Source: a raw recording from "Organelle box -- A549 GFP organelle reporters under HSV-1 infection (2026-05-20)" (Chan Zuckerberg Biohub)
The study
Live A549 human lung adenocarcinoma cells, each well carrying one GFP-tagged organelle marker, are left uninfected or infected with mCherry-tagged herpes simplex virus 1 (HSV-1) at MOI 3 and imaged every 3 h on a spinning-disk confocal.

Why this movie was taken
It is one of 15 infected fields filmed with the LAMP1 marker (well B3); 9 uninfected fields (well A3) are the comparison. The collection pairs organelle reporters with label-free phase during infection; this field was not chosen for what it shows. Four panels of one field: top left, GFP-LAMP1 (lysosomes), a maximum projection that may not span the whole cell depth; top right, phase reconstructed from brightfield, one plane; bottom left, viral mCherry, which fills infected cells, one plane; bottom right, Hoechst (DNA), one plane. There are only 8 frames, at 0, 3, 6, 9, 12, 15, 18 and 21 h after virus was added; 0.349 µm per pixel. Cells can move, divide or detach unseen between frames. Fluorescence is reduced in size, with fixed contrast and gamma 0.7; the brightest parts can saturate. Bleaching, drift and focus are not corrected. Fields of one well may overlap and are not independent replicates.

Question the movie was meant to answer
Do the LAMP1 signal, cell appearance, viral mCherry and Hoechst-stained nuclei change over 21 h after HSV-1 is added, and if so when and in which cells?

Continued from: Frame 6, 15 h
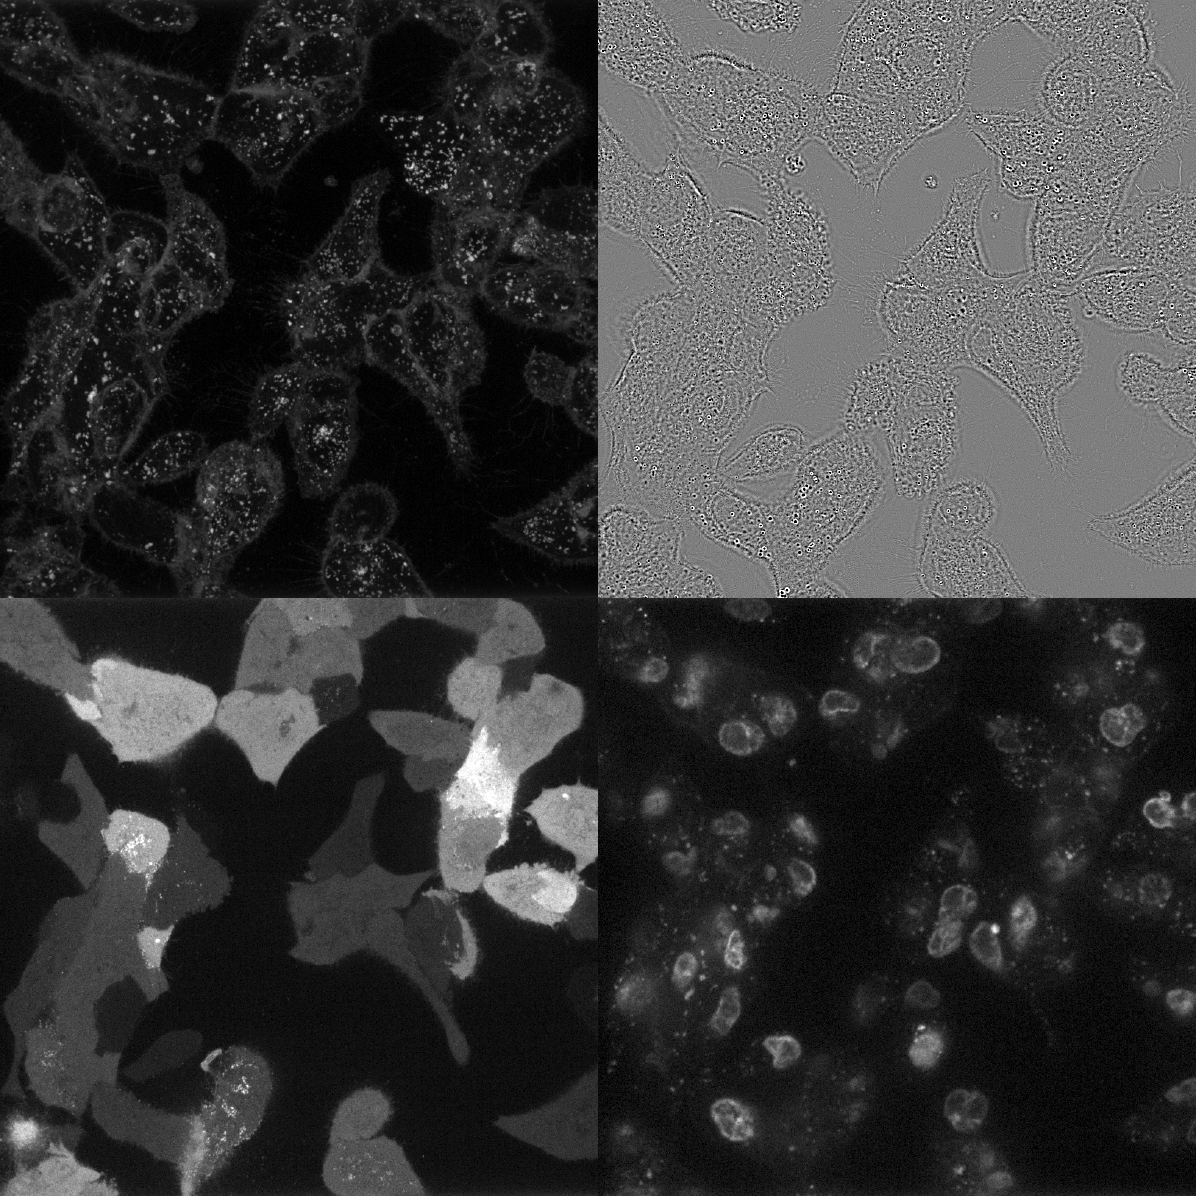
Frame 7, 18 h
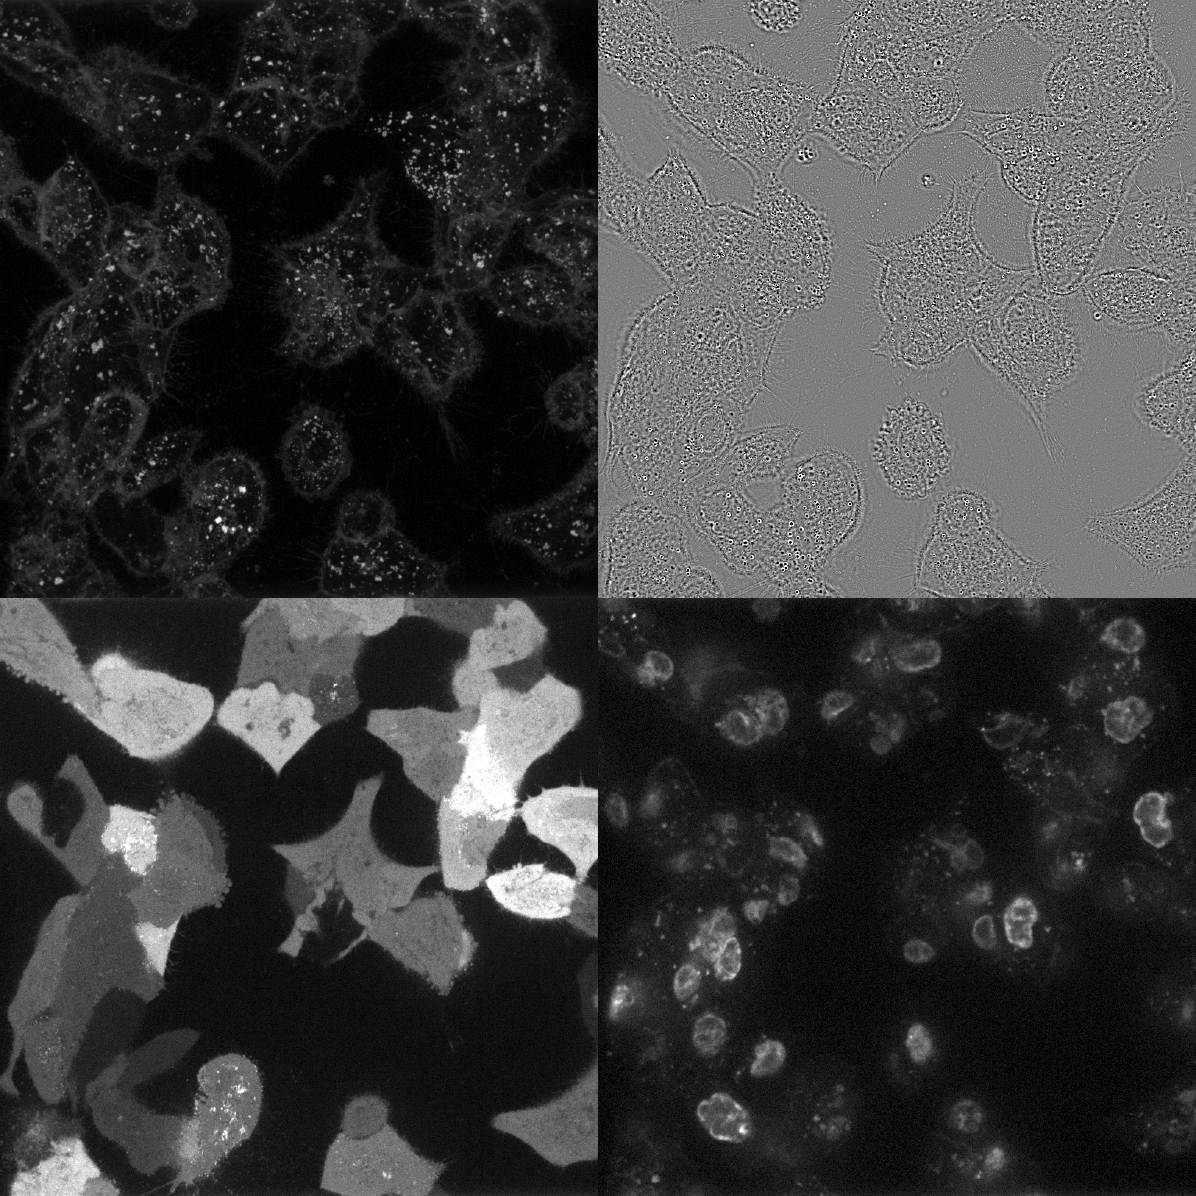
Infected cells keep accumulating viral protein, and cytoplasm may still be merging in the centre. mCherry rises in most positive cells and saturates in the brightest right-hand ones; in the central group it more than doubles. The spindle, half as bright as the core at 15 h behind a sharp border, has nearly caught up and both that mCherry step and the LAMP1 line have faded, as expected if the two cells fused, although converging expression would look similar. The formerly tailed cell has nearly the same level but keeps an outline in LAMP1 and phase. The left patch consists of adjoining areas with different levels and sharp borders, so most neighbours there remain separate.

The tail has withdrawn, leaving thin fibres, and several infected cells now have scalloped edges, suggesting continuing loss of adhesion and cortical remodelling. Of the two mCherry-dark cells below the centre, one has rounded up alone with a bright nucleus. The other probably moved against the central group, where mCherry-positive processes border a dark area.

LAMP1 puncta cluster in and beside that dark area, so part of the cluster may belong to the arriving cell. Puncta are enlarged in a lower-left cell that also holds mCherry puncta, but the two sets mostly do not coincide, giving no support for lysosomal delivery of the reporter. Rim-like nuclei persist.

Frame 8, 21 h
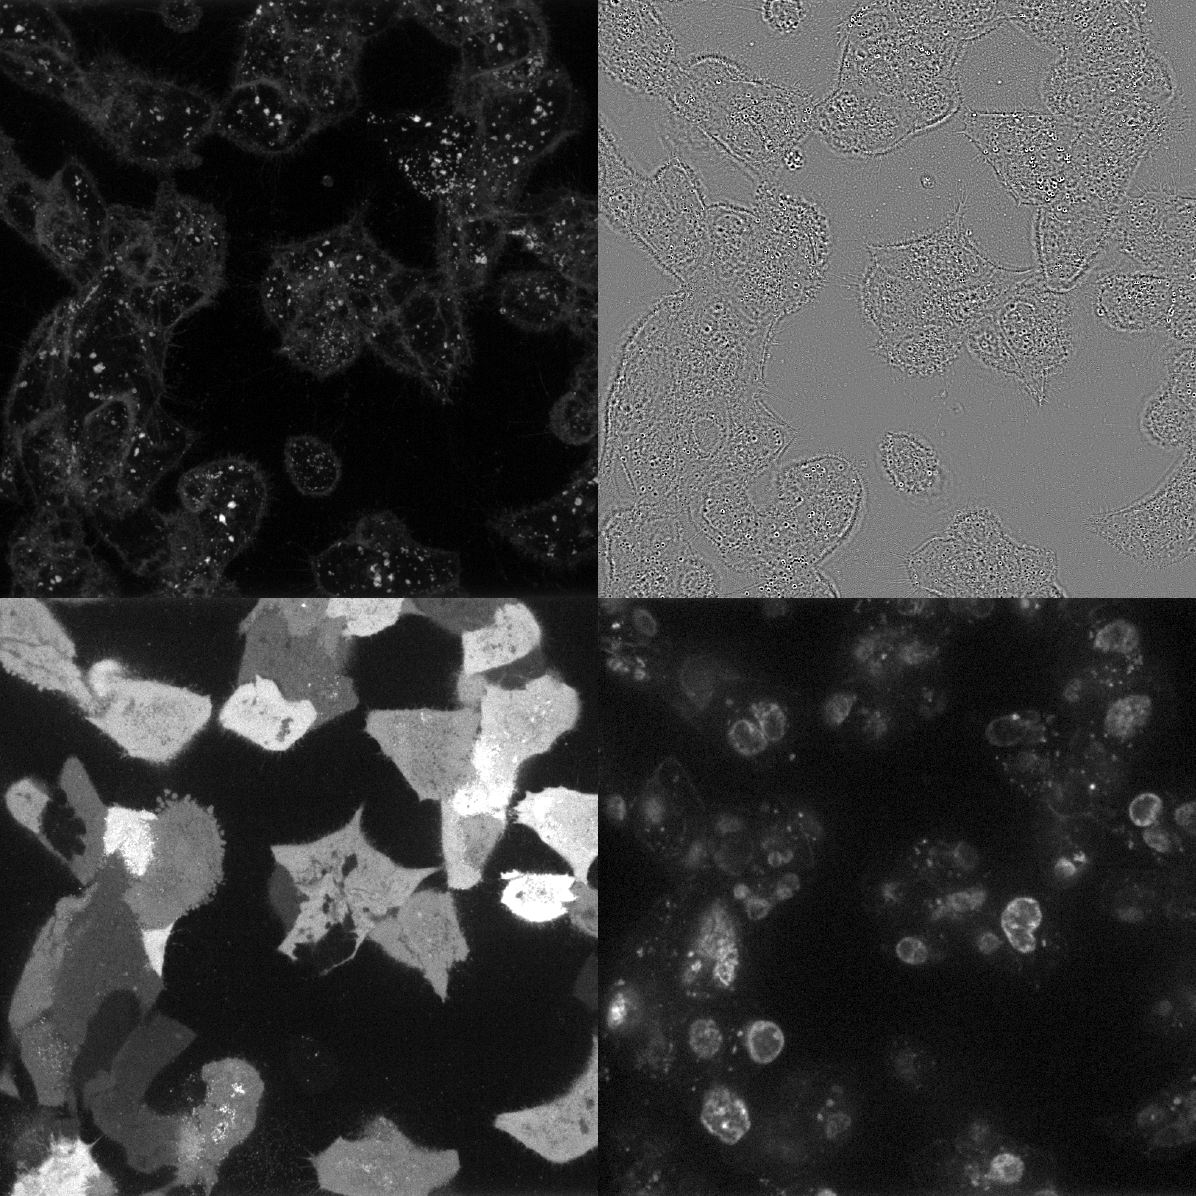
By 21 h infection is deepening within largely intact cells, not causing wholesale lysis. In other work, the viral pUL7–pUL51 complex stabilises focal adhesions, and cells infected without it round up faster (PMC5215335), which might help explain this persistence. Viral mCherry rises clearly in the central group, whose main area now slightly outshines its lower-right partner across a visible border, so cytoplasm does not mix freely between those two; fusion elsewhere in the group remains possible. The mCherry-free area there has narrowed and broken into irregular gaps, probably where positive processes spread over or interdigitate with the dark cell.

Chromatin displacement is still reaching later cells: in one mCherry-dim cell at the lower left, a lumpy nucleus has become round with a Hoechst rim, while the bright nucleus beside the central group has a smoother rim. Infected margins remain scalloped, and knobs on the rounded left cell look more distinct, suggesting blebs or retracting contacts.

The isolated mCherry-dark cell has shrunk to a little over half its 18 h area and its nucleus has dimmed; faint mCherry puncta there could mean late infection, uptake or debris, and its nucleus may have left the plane. LAMP1-positive lysosomes persist, though the central cluster looks more dispersed, so its clustering was not lasting.

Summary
HSV-1 uses the host nucleus to express and replicate its genome, while the lysosomes marked by LAMP1 belong to the membrane system that new virions must cross. At 0 and 3 h, the A549 cells formed a crowded layer with more than two thousand dispersed LAMP1 puncta, mottled nuclei and no detectable viral mCherry. By 6 h about half a dozen cells or patches expressed mCherry, and the layer had begun to retract. By 9 h some mCherry-positive nuclei held Hoechst mainly in a rim, probably because replication compartments had pushed chromatin outward. Expression reached about half of the cell area by 12 h and three quarters by 15 h, as cells contracted into islands joined by thin fibres. From 18 to 21 h mCherry kept rising at very unequal levels, margins became scalloped, and most remaining cells stayed attached and intact, although earlier cell loss is not excluded. The LAMP1 population shifted gradually toward fewer, coarser puncta. Local fusion is plausible in the central group between 12 and 18 h, where one mCherry level spread across cells as LAMP1 borders faded, but it is not proven; sharp mCherry borders persisted elsewhere.

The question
The movie answers most of it, and uninfected fields strengthen the link to infection. Viral mCherry was absent at 0–3 h, in a minority at 6 h, in most of the layer by 15 h and brighter at 21 h. Cell appearance changed too: gaps opened from 6 h and filled a third of the field by 21 h, whereas three uninfected fields closed their gaps, although they began less crowded. Visible nuclei roughly doubled in two of these, while here no clear mitotic figure appeared after 6 h. Nuclear rims appeared in some mCherry-positive cells at 9 h and were usual among in-focus nuclei by 15 h; uninfected nuclei stayed mottled. Overall Hoechst dimming occurred in uninfected fields too, so dimming alone is not a viral effect. LAMP1 puncta fell from about 2,900 to 850 while cell-covered area fell by a third, and the large fraction rose from 5% to about 14%, against 5–7% in uninfected fields at 21 h. Projection depth and cell rounding could still contribute. The comparison is between single wells, so culture differences are not excluded.

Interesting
1. Retraction came early. Gaps opened at 6 h beside many mCherry-dark cells, so adhesion may fail before the reporter is visible. Two other infected fields also opened wide gaps by 9 h, while uninfected fields did not, which makes shared imaging stress less likely. I am confident of the order but not the mechanism. UV-inactivated virus, a density-matched control and an immediate-early reporter would test it.

2. Onset and level varied widely, and neighbours still differed sharply at 21 h. This could reflect genome dose, cell state or secondary spread. The variation is certain; its source is not. Adding neutralising antibody after entry would reduce extracellular spread but may spare cell-to-cell spread; genome FISH could measure dose.

3. mCherry specks appeared from 9 h, early on beside a strongly infected cell deforming around a dark neighbour, and later within that neighbour's area. It had enlarged LAMP1 puncta by 18–21 h, but the two sets mostly did not coincide. Uptake of a neighbour's material, viral assemblies or debris fit better than simple lysosomal delivery, though the channels sample different depths. My confidence is low. Matched z-stacks, capsid staining and bafilomycin treatment could separate these.

